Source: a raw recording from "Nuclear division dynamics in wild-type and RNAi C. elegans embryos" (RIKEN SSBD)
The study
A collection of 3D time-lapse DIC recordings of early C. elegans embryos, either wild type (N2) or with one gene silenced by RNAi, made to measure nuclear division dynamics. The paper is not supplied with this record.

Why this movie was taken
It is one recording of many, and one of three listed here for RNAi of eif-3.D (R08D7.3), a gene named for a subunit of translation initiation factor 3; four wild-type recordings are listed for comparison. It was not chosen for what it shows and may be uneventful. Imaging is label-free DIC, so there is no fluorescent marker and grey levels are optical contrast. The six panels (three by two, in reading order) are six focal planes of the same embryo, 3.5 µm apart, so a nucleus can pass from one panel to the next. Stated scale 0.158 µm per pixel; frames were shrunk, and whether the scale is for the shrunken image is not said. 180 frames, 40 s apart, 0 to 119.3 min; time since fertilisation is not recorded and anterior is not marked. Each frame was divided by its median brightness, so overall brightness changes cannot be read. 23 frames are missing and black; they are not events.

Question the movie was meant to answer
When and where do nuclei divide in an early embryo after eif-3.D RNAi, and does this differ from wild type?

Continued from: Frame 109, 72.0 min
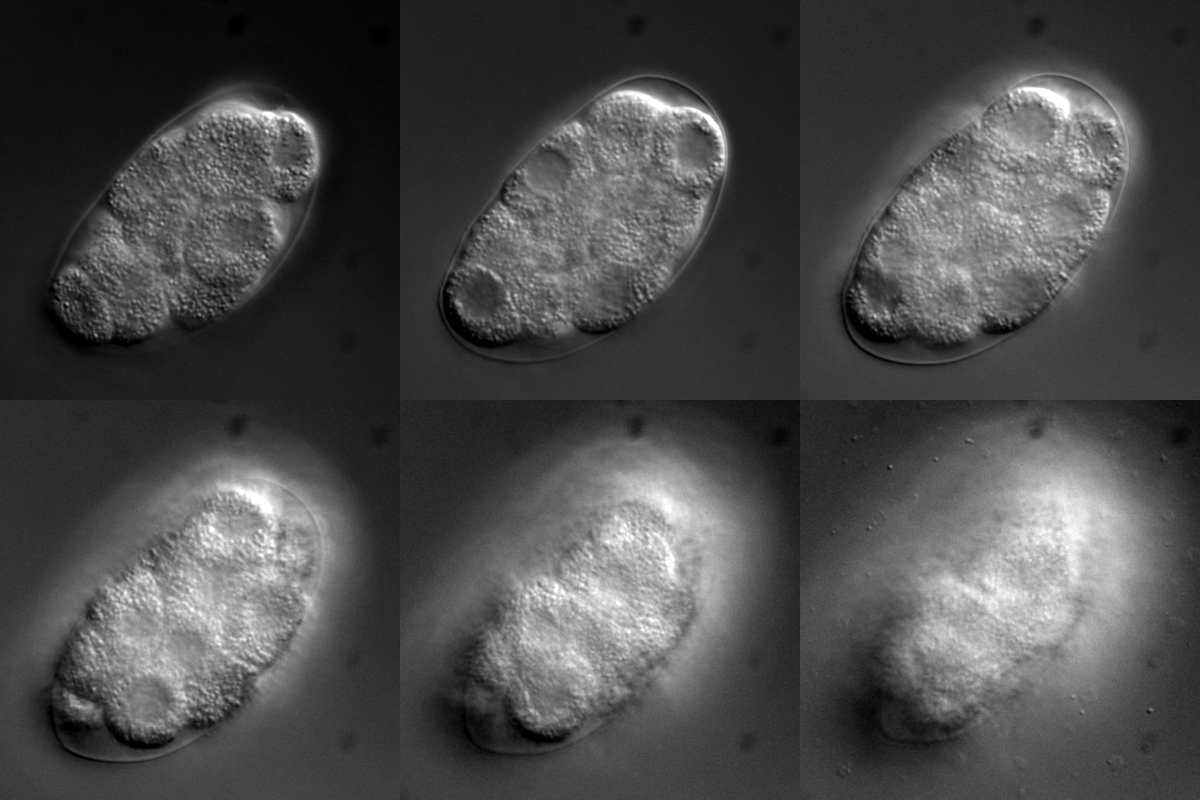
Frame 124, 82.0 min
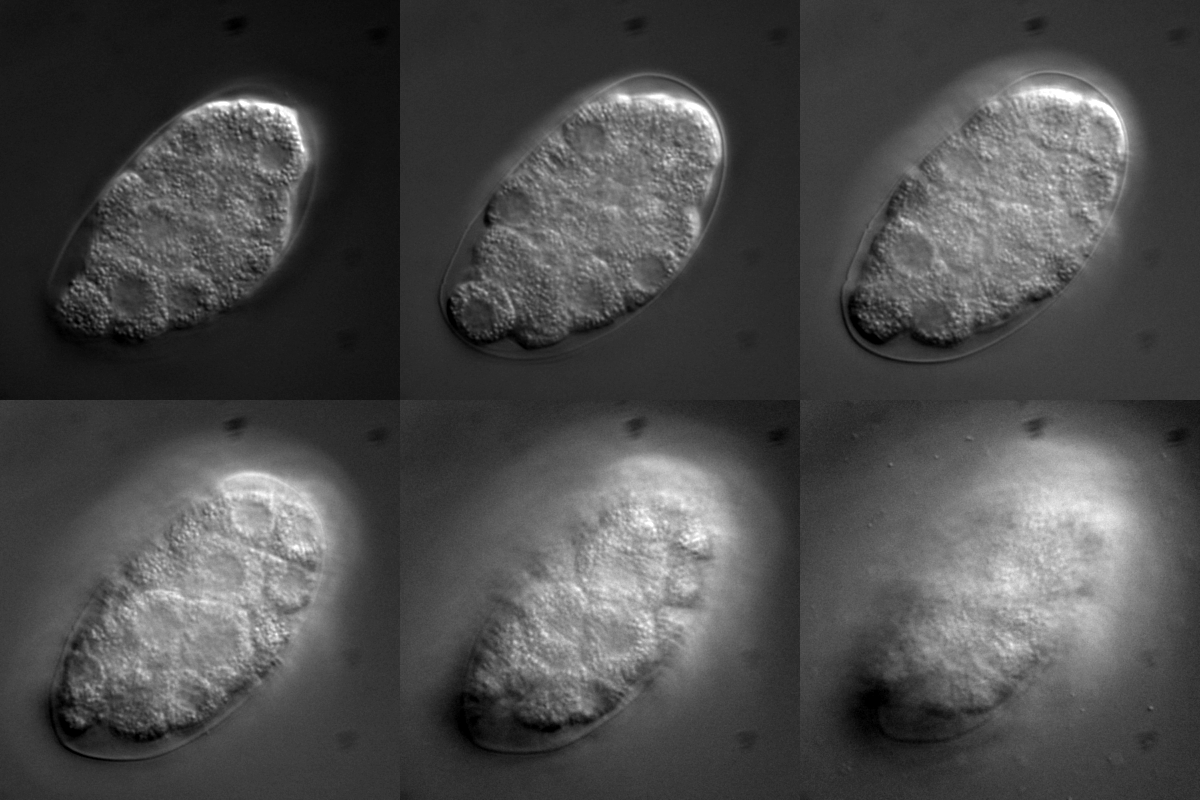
The AB lineage has probably gone through another nearly synchronous division, from eight cells toward sixteen, and re-entered interphase, with P3 dividing just behind it. The large AB nuclei remain visible at 73.3 min but are mostly gone by 75.3 min, consistent with envelope breakdown. By then, new clefts already separate small lobes on the deep anterior flank, and the large dorsal posterior AB cell, whose nucleus faded at 74.6 min, is splitting too. Smaller nuclei appear from 77.3 min, and by 82 min crisp boundaries divide more compact cells. Cleavage without growth explains the smaller cells and nuclei. Roughly 18 minutes separate these furrows from the last round, a modest lengthening also seen in wild type.

P3's nucleus was clear until 75.3 min and hazy at 76 min; at 76.7 min a small smooth cell appears beside it deeper at the pole, and both soon hold nuclei. These are probably D and the germline cell P4.

Two large adjoining cells deep in the middle keep their nuclei throughout, the more dorsal probably MSp and the more ventral probably Ea. Ep and two superficial posterior cells, probably C's daughters, also stay in interphase. No eif-3.D timing defect is evident.

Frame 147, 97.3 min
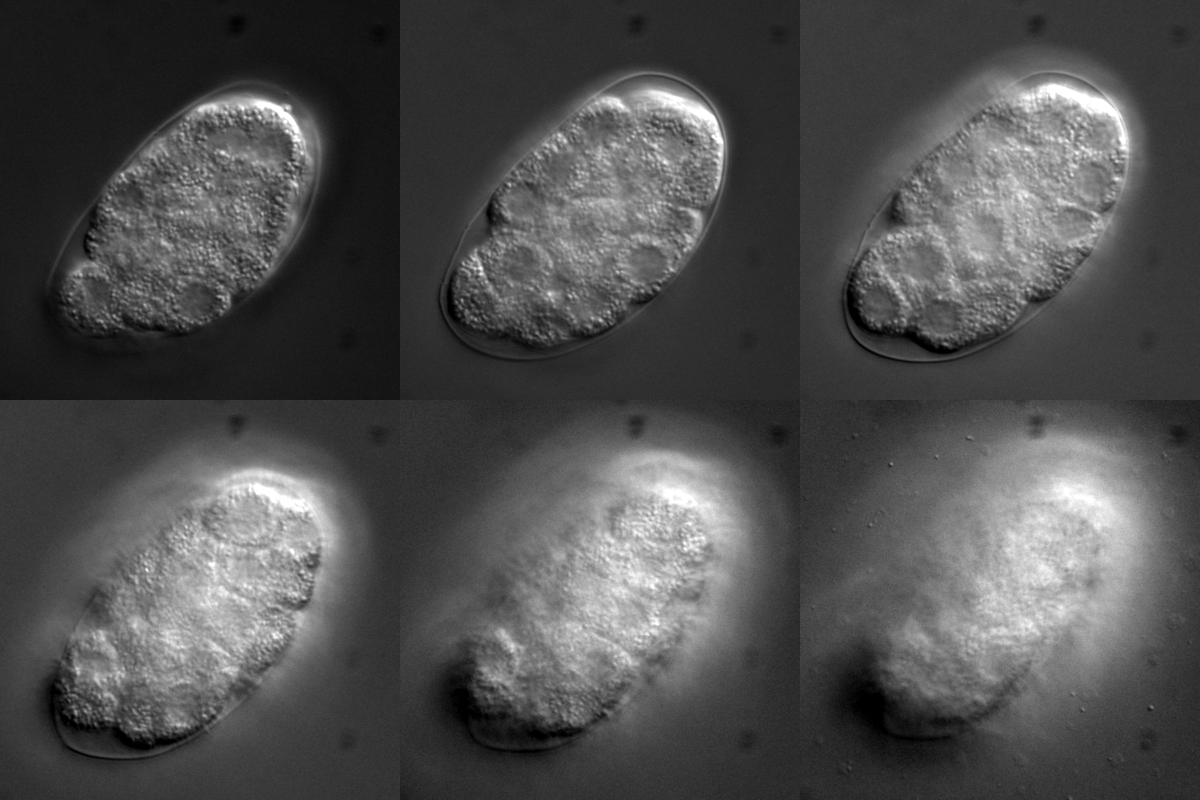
The MS daughters divided during this interval, while the AB cells passed most of it in interphase and are now starting another mitotic round. MSa's and MSp's nuclei were distinct at 83.3 min, hazy by 84 to 84.6 min and gone by 85.3 min; the cells then lengthened, and new boundaries appeared at 86 to 86.7 min. That is about 21 minutes after MS itself divided, close to the 22 to 24 minutes reported for wild type (PMC4152275).

The AB nuclei stay visible to about 92 min. By 97.3 min they are faint in the superficial anterior cells, probably from envelope breakdown, though several dorsal cells still keep theirs. That is about 22 minutes after the last breakdown, a longer cycle, as in wild type; I cannot identify secure AB furrows yet.

One superficial posterior cell, probably a C daughter, kept its nucleus through 92.6 min and lost it by 94.6 min; by 96.7 min a rounded cell with a nucleus bulges nearby, so it probably divided.

Ea and Ep keep large nuclei throughout, as expected from their long cycle. Ea has come to lie centrally, with other cells between it and the ventral surface. This fits the start of gastrulation, although a roll of the embryo could contribute. No eif-3.D arrest is evident.

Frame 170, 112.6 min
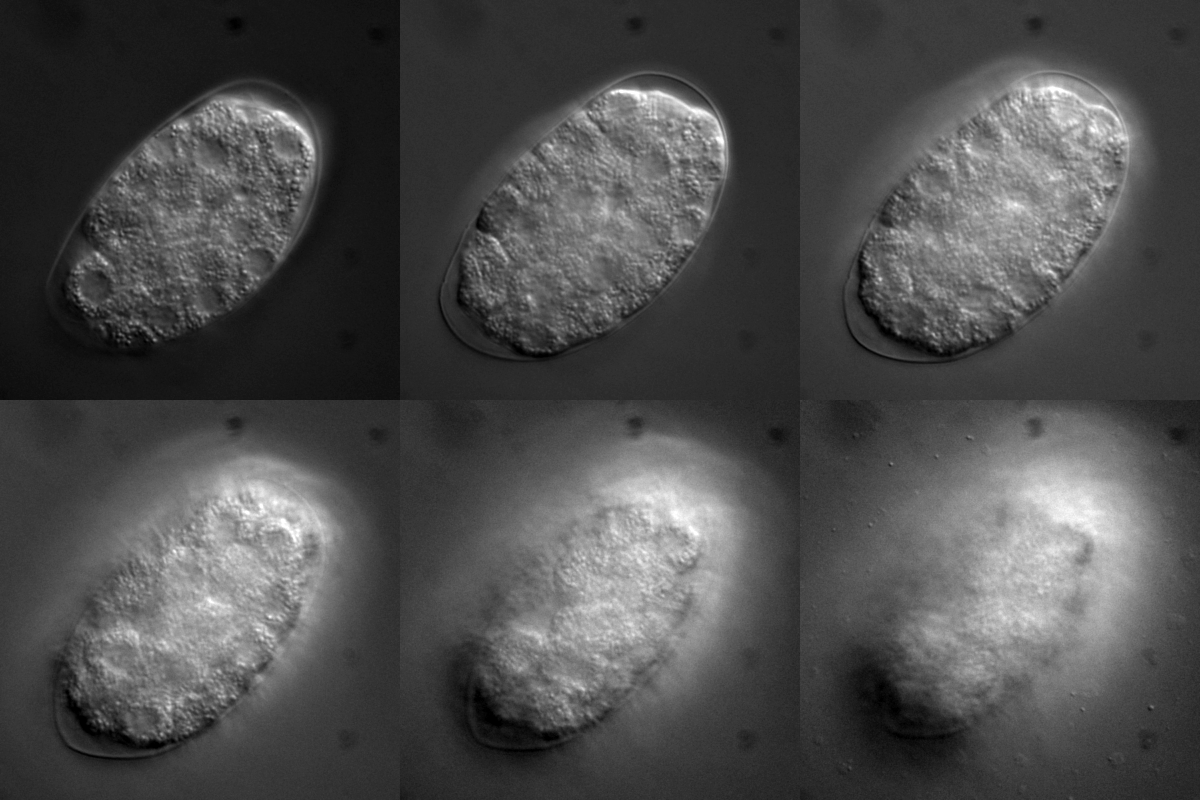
The AB lineage has probably completed another round, from about 16 cells toward 32, and returned to interphase, and the E daughters have followed it into mitosis. Clefts between bulging anterior lobes at 100 min support the mitotic onset inferred at 97.3 min. By 102.6 min the rim is scalloped by smaller cells, and small nuclei appear by 105 to 107 min. A deep anterior cell still has a broad clear area at 100 min, so the round is not perfectly synchronous. Roughly 24 to 25 minutes separate these furrows from the last, continuing the lengthening also seen in wild type.

The central nucleus, probably Ea's, narrows and fades by 107.3 min, and the large one just posterior to it, probably Ep's, is hazy at 108 to 108.6 min and gone by 110.6 min. Movement in depth could contribute, but mitosis of both is likely. It would come about 42 minutes after E divided and roughly 22 minutes after the MS daughters; in wild type these intervals are about 42 and 19 minutes (PMC4152275). The E lineage's long cycle therefore looks preserved.

By 112.6 min the clefts have closed into a smoother outline, as expected when mitotic tension falls and contacts broaden. One posterior cell still bulges with an intact nucleus. No eif-3.D arrest is evident.

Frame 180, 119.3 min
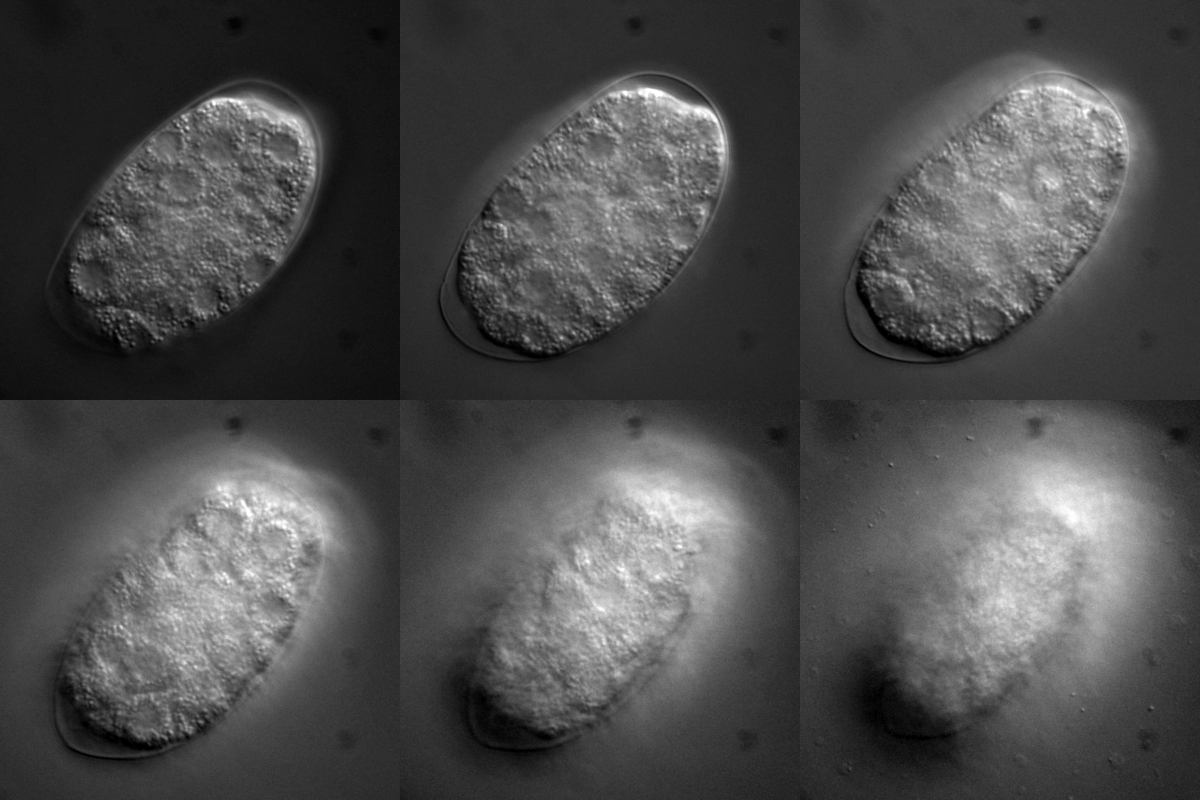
The embryo is mostly in interphase as the recording ends: the nuclei of the roughly 32 probable AB descendants enlarge and become distinct across several upper planes. No synchronous loss of nuclei follows. About 19 minutes after the last AB furrows, this is expected because the preceding interval was 24 to 25 minutes.

Some cells are still changing shape. At the posterior pole, the rounded cell that bulged beside a notch at 113.3 min flattens against its neighbours by about 116 min. Its nucleus stays clear, so it is relaxing or being pushed in rather than dividing. Deeper clefts at 114 to 116 min also become indistinct; late cytokinesis followed by relaxing cortical tension would fit, but shifts in depth remain possible. Gastrulation cannot be confirmed from the late frames.

Over the movie, the order of early divisions (AB, EMS, P2, then MS and E, C and P3), the lengthening AB cycles and the long E-daughter cycle resemble wild type. Neither RNAi efficiency nor translation is visible, so subtle eif-3.D delays require measurement against the controls.

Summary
This *C. elegans* zygote uses maternal supplies to cut a fixed volume into progressively smaller, unequal and asynchronous cells. Its pronuclei meet (3.3 min), its pseudocleavage furrow relaxes (by 4.7 min), the pronuclei centre and rotate, and their outlines disappear at about 9.3 min. The zygote then divides into a larger AB and a smaller P1 (10.7–14.7 min). AB begins furrowing by 26.7 min and P1 by 28.7 min, giving four cells in a rhomboid by 30 min. ABa furrows by 42 min, EMS by 46 min and P2 by about 50 min. Later AB-lineage rounds furrow at roughly 57, 75 and 100 min, so intervals lengthen from about 15 to 18 to 25 min. Between them come MS and E (65–66 min), probably C (about 70–72 min), P3 (about 76.7 min), the MS daughters (about 86 min) and the E daughters, in mitosis from about 107 min.

In each early cycle, nuclei re-form, swell and become central, then vanish at mitosis. Clefts often open as cells divide and close in interphase, consistent with cortical tension rising and falling. By 119.3 min, many small nuclei mark interphase cells, probably including about 32 AB descendants. Spindles, polarity proteins and signalling are inferred, not seen.

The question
The movie answers this partly. Through P2's division, when and where cells divide is readable: first cleavage is unequal and nearer the posterior (10.7–16 min), AB leads P1 (26–30 min), and AB daughters lead EMS, then P2 (40–50 min). MS and E can also be followed; C, P3 and later cells are named with less confidence because nuclei shift between planes and some frames are missing.

Order, asymmetry and lengthening cycles resemble wild type, with no arrest. The MS and E daughters' cycles (about 21 and 42 min) are close to published wild-type values (22–24 and 40–42 min, PMC4152275). In two of the wild-type controls, judged roughly in one focal plane, about 14 min separate the first furrow from AB's and about 13–14 min separate AB's from ABa's; here both are about 15 min. A small slowing is therefore possible but not established from one embryo at this sampling. Near-normal division could mean effective maternal stores, a dispensable subunit, or weak RNAi.

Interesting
1. In the upper planes, AB's furrow enters from its free side with no matching indentation toward P1 (26.7–27.3 min), although deeper down the cell already looks two-lobed. Contact with P1 may inhibit ingression, or an off-centre spindle may favour the free cortex. The one-sidedness is fairly sure only in those planes; its cause is not. Imaging labelled myosin, membrane and tubulin in intact embryos and isolated AB cells would test this.

2. AB swings about 20 degrees as it elongates (26–26.7 min). Shell confinement could turn a transverse division into the dorsal-ventral layout. The turn is clear, but confinement is a guess; removing the shell or changing its shape, while tracking spindles, would test it.

3. ABa's daughters are offset in depth and along the anterior axis (42 min), possibly the chiral skew that sets left-right handedness. I am moderately sure of the offset, but not of handedness, since image mirroring is unknown. Calibrated stack orientation, labelled spindles and cortical-flow imaging, with perturbed actomyosin, would test it.

